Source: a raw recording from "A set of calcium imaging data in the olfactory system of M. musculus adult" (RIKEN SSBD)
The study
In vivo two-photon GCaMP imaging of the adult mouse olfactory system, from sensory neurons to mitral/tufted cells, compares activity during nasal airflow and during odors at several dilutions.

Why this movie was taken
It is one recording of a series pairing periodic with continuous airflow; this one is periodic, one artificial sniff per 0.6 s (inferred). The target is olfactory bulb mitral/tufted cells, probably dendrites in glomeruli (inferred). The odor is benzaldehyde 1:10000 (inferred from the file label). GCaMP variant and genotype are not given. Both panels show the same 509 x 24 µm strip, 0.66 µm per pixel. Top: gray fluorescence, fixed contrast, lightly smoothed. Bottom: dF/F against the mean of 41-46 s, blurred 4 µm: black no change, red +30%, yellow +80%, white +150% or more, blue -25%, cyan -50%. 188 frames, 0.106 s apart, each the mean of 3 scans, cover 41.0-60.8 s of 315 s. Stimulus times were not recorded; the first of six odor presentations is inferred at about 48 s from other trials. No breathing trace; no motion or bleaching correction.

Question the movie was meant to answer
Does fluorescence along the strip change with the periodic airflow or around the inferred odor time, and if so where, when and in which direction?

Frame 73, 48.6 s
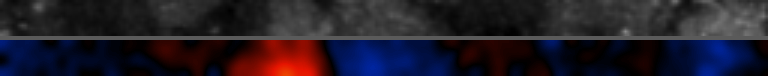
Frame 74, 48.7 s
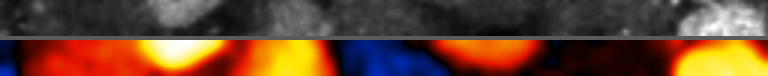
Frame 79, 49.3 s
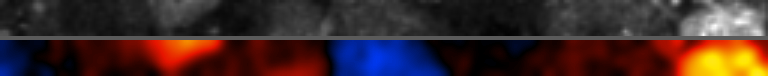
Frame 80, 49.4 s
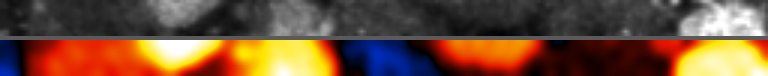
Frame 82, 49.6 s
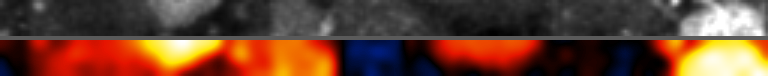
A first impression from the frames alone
The odor gives two strong volleys and no third, at an interval not fixed by the artificial sniff. Seen: five patches rise together near 48.7 s and again near 49.4 s, about 0.65 s apart. By 50.0-50.4 s they are at or below their means, although small sniff-paced cycles continue in the end glomerulus's neighbour. From the notes: the same tissue under continuous airflow also gives two volleys, about 0.74 s apart. Inference: sniffing may only adjust the timing of a pair set elsewhere, such as a short odor pulse, an intrinsic glomerular rhythm, receptor adaptation or presynaptic inhibition of sensory axons. A pair close to the sniff interval without sniffing is not what simple inhalation-gated delivery predicts.

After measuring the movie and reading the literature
Two odor bursts, perhaps two delivered odor pulses
In one recording with sniffing and one with steady airflow, the same five patches of a mouse's olfactory bulb flash twice and not a third time after the odor; two brief odor pulses would explain this most simply, but the odor delivery was not recorded.

The decisive test, the odor or valve trace, cannot be run: it is not in the files. What follows is firm for what was seen and only inferred for its cause.

SEEN. Each patch is probably a glomerulus, where mitral/tufted dendrites gather. With artificial sniffs, 5 of 5 patches flash twice, with half-rises at 48.70 and 49.33 s. With continuous airflow the same 5 of 5 flash twice, at 48.66 and 49.40 s. That is two odor presentations in all. The two volleys are about equal (median ratio 0.98); the second is larger in 16 of 38 and 18 of 38 bins. No third volley follows; in the periodic movie 0 of 38 bins exceed 0.5 when it would be due. A patch that ignores the odor still shows the third sniff at 49.90 s. Three regions later rise slowly in both movies, so the return to baseline is temporary there. The observation is confirmed.

The interval depends on airflow: 0.634 s with sniffs and 0.731 s without, longer in 38 of 38 bins at each of three thresholds. This supports the first reader's remark that sniffing adjusts the interval, in one pair of trials with neighbouring bins.

INFERRED. The pair does not need sniffing. Two odor pulses set by the rig is the simplest cause (about 70%): all five patches share the interval within each movie, keep their onset order, and the record says the odor may be pulsed in continuous flow. A short odor pulse was among the first reader's options, so the interpretation is partly supported.

AGAINST THIS READING. One fixed pair of pulses does not predict the 0.1 s change unless arrival differs. The volleys lie within 0.11 s of the extrapolated sniff peaks, but 8 of 10 come early, and the continuous-flow volleys occur at almost the same times, so this match says little. Equal timing from recording start would also result from an internal rhythm begun by a clocked odor. Onsets are tighter in the second volley. One small spot responds far more to it. An intrinsic pair (about 15%) or an onset and offset response (about 12%) remain possible.

DATA HANDLING. Averaging three scans does not split one response (simulation), though it limits timing to fractions of a 0.106 s frame. Smoothing and the dF/F display act in space or on color, and I used the gray values. The end patch clips, which blunts its peaks but cannot create the pair seen in four unclipped patches. Movement near the volleys is under one pixel in the sampled frames. The excerpt holds one of six presentations, so reproducibility is unknown.

KNOWN. Mouse mitral/tufted cells follow externally timed odor pulses and inhalations. Beyond that, only the unexplained interval difference is left.

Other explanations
1. One odor step with ON and OFF responses, about 12%. For: two events under steady flow; the small spot prefers volley 2 (1.14 against 4.11). Against: in 5 of 5 patches both events occur in the same order with amplitude ratio near 1. Known concentration-change responses are direction-selective, in a subset of cells. Not testable without odor duration.
2. Intrinsic rhythm, adaptation or presynaptic inhibition making a pair from one odor step, about 15%. For: a pair without sniffing, an interval that changes with airflow mode in 38 of 38 bins, a second volley with tighter onsets, and a dip to -0.2 to -0.4 afterwards in several patches. Against: one shared interval in 5 of 5 patches and stop after two. Clean continuous flow gave no slow rhythm in rats, but that was without odor. Adaptation alone is not supported: volley 2 is about as large as volley 1.
3. Leftover sniffing in the continuous movie, about 2%. At 1.67 Hz four of five patches are at the level of other frequencies; the end patch is 0.040 against a median of 0.014 but below its own maximum of 0.062 elsewhere.
4. Motion, averaging or display, about 1%. See full report.

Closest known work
NEAREST OPENED: PMC9145232, passages read. Mouse mitral/tufted cells couple to odor pulses at 2 and 20 Hz. Same: output follows externally timed pulses. Differs: electrophysiology with known pulses. What is left as new if the odor was pulsed: nothing beyond one further example.
PMC6597857, passages read: artificial inhalation at 0.25 Hz locks responses to each inhalation; no continuous flow.
PMC8127944, passages read: mitral/tufted calcium signals follow measured odor fluctuations in awake mice.
PMC3027679, passages read: rat, simulated and continuous nasal flow; continuous clean air gives no slow rhythm.
PMC6397952, passages read: direction-selective responses to concentration change.
PMC12506969, passages read: summarises Iwata 2017; nothing on volley number.
PMC13304163, search result only: odor pulses and breathing phase.

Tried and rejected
Motion, repeated frames and clipping as the source of the pair. Averaging three scans: a simulated single 1.2 s response keeps one peak. Residual sniffing in the continuous movie. A failed third sniff. Sliding-window sniff amplitude after the volleys: mixed, about halved in the left rounded and end patches, normal in far-left and right-of-middle, no claim made. Corrected from my first draft: volley 2 is not larger in most patches (2 of 5; 16 of 38 bins), and fit to the sniff clock is weaker evidence than I had written. Searches did not find the source paper.

